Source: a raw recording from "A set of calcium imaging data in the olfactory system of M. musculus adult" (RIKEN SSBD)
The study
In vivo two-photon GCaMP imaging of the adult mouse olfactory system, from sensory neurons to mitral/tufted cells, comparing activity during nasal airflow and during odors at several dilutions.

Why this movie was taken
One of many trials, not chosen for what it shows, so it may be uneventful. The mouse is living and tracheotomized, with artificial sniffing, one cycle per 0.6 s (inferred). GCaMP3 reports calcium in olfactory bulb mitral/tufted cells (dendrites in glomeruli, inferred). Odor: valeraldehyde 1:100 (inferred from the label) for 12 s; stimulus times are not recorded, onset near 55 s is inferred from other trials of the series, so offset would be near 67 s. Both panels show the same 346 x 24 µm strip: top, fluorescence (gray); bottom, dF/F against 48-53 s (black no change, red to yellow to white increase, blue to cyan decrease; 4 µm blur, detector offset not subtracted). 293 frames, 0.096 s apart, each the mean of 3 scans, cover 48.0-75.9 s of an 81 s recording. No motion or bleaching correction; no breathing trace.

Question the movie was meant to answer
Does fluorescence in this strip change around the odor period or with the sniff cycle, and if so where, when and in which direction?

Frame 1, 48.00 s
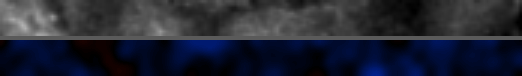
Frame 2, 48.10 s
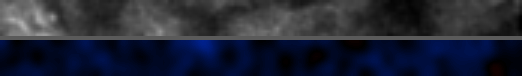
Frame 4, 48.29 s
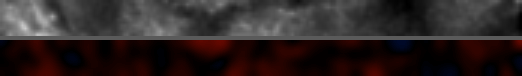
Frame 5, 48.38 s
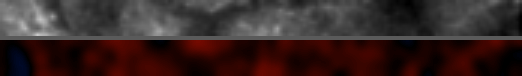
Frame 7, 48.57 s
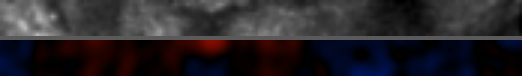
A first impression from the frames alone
Odor shifts glomerular timing within the sniff in different directions. Measured in the notes: under airflow alone the brightest patch leads by about 0.1 s. During odor the far third peaks about 0.1 s earlier in the cycle than it does under airflow, the second patch up to 0.1 s later, and the brightest patch does not move. The far third returns to its old phase afterward, and repeat trials of the field agree. Sniff-phase coding is well known, but opposite shifts of neighbouring glomeruli relative to their own airflow phase would mean that odor is not simply added to the airflow drive. Inference: receptor onset latency, feedforward inhibition, or replacement of a slow mechanosensory drive by a faster odor drive. The shifts are close to one 0.096 s frame, and GCaMP3 waveform changes could mimic a shift.

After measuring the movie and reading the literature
Odor shifts neighbouring glomeruli's sniff timing oppositely
In all four repeat trials of one field in one mouse, valeraldehyde made one part of an olfactory-bulb strip peak about 0.1 s earlier in each sniff and a neighbouring part about 0.07 s later than under plain airflow, and both largely went back afterwards, which fits the odor phase coding this dataset was probably made to show.

What is missing comes first: no blank trial, airflow trace, second odor or second animal was available, so this is one field seen four times, and no cause was tested.

Between sniffs of clean air the strip already pulses at the sniff rate. The brightest patch leads; the second patch, middle patch and far third peak together about 0.11-0.13 s later. Valeraldehyde splits that shared timing. In 4 of 4 trials the far third moves 100-120 ms earlier and the second patch 58-85 ms later; the brightest patch shows no significant move, though it is noisy. Needing no airflow trace: second patch and far third, within 21 ms of each other under airflow, end up 185-196 ms apart, and are 15-33 ms apart after odor. Return is therefore good but not exact: the region beside the far third stays 15-31 ms early, and the brightest patch's weak rhythm returns inconsistently.

The shifts are about one frame, but sampling, display gamma and three-scan averaging are unlikely sources. Cycles drift through the frame grid, injected lags are recovered with 7 ms spread, and whole-waveform correlation agrees, although the far third's peak moves more than its trough, so its shape changes too. Assumed sniff frequency alters sizes but not the two signs. Static sensor nonlinearity gives at most about 6 ms. The original scans could not be checked.

The interpretation needs correcting. The odor-added rhythm has one timing, within 17 ms, in the brightest patch and far third. Being several times larger than the airflow rhythm, it leaves the leading patch nearly in place and pulls the lagging third earlier. Adding two rhythms can therefore move neighbours in different directions, and opposite shifts do not argue against it; equally, a sum can always be fitted, so addition is not proved. One common odor drive fails in the zone between, where the added rhythm lags by 193-279 ms of a 600 ms cycle while average fluorescence rises. Late excitation or inhibition could do this. Against direct mirroring, the second patch followed the far third cycle by cycle in only 1 of 4 trials.

It is probably not new. The record says strips were scanned fast to follow sniff cycles under airflow and odor; the likely source, not opened, is titled "Mechanosensory-based phase coding of odor identity in the olfactory bulb" (reference), and as I remember it reports odor-induced phase shifts. The nearest paper opened, PMC7378796, shows odor advancing mitral but not tufted spikes. Only the delayed, near-antiphase zone might go further.

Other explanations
1. Late odor excitation versus inhibition in B/C, not separable here; about 55/45. For inhibition: near-antiphase component. Against, or at least no support: mean level rises in 4 of 4, and cycle-by-cycle antiphase amplitude in B follows E's amplitude in only 1 of 4 trials (r = -0.15, 0.82, -0.01, 0.12; n = 11 cycles each) and A's in none (0.08, 0.25, -0.49, -0.37). For late excitation: rising mean, delayed onset.
2. GCaMP3 kinetics or saturation: about 4%. Static Hill nonlinearity with linear kinetics moved the fundamental by at most about 6 ms. A and E both gain amplitude several-fold but only E moves; B grows only 1.4-1.9-fold and moves. Activity-dependent indicator kinetics were not simulated.
3. Frame rate or averaging: <2%; not checked on raw scans.
4. Negative electronic or optical crosstalk from A/E into B: about 3%. The antiphase component is spatially structured (B -12 to -16, gap2 -1 to -4, C -5 to -9 units) and does not follow A or E cycle by cycle in 3 of 4 trials.
5. Motion, out-of-focus neuropil: motion small; axial motion untested. Neuropil mixing is likely, so the late zone may not be single glomeruli.
6. Sniff clock or flow shift at the odor valve: would move all regions alike; cannot explain the roughly 170-200 ms B-E change, but could change which region counts as "unmoved".
7. Change of waveform shape: part of E's shift (its trough moves less than its peak), not all.

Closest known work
Nearest opened: PMC7378796: putative mitral cells advance spikes with excitatory odors (268.6 to 206.7 ms after inhalation), putative tufted cells do not (150 vs 160 ms). Same: odor advances some and leaves others. Differs: patch recordings of single cells, no glomerular delay. Left over: a delayed, near-antiphase zone beside an advanced one, in one field.
Iwata et al. 2017 Neuron (no PMC id found, not opened): from title and memory the same phenomenon and preparation; opposite shifts not verified there.
PMC5179112 (passages opened): simulated sensory-evoked phase shifts of mitral/tufted activity, mostly from intraglomerular inhibition. Differs: model; no odor imaging in the passages read.
PMC6597857 (passages opened): artificial inhalation, two-photon, diverse mitral/tufted latencies; feedforward inhibition may underlie late ones. Differs: single inhalations.
PMC8059884 (passages opened): glomerular latencies largely from sensory neurons, little evidence for lateral suppression. Mechanism only.
PMC12236928 (passages opened): outputs of later-activated glomeruli mostly inhibited early in the odor response. No airflow rhythm comparison in the passages read.

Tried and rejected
As causes: saturation, duplicate frames, in-plane motion; zero clipping and gamma; assumed sniff frequency, 1.6645-1.671 Hz (signs of B and E hold, size moves by up to about 25 ms from the 1.668 Hz values, A's immobility is not exact); split-half null; estimator bias and 3-scan averaging; static sensor nonlinearity; uniform negative crosstalk; sine-fit dependence (waveform cross-correlation agrees). Tested and failed: one common odor phase for all regions (holds for A, D, E; fails for B, C, gaps); cycle-by-cycle mirroring of E by B (1 of 4). Could not be run: blanks, other odors, airflow trace, raw scans, sensory axons.

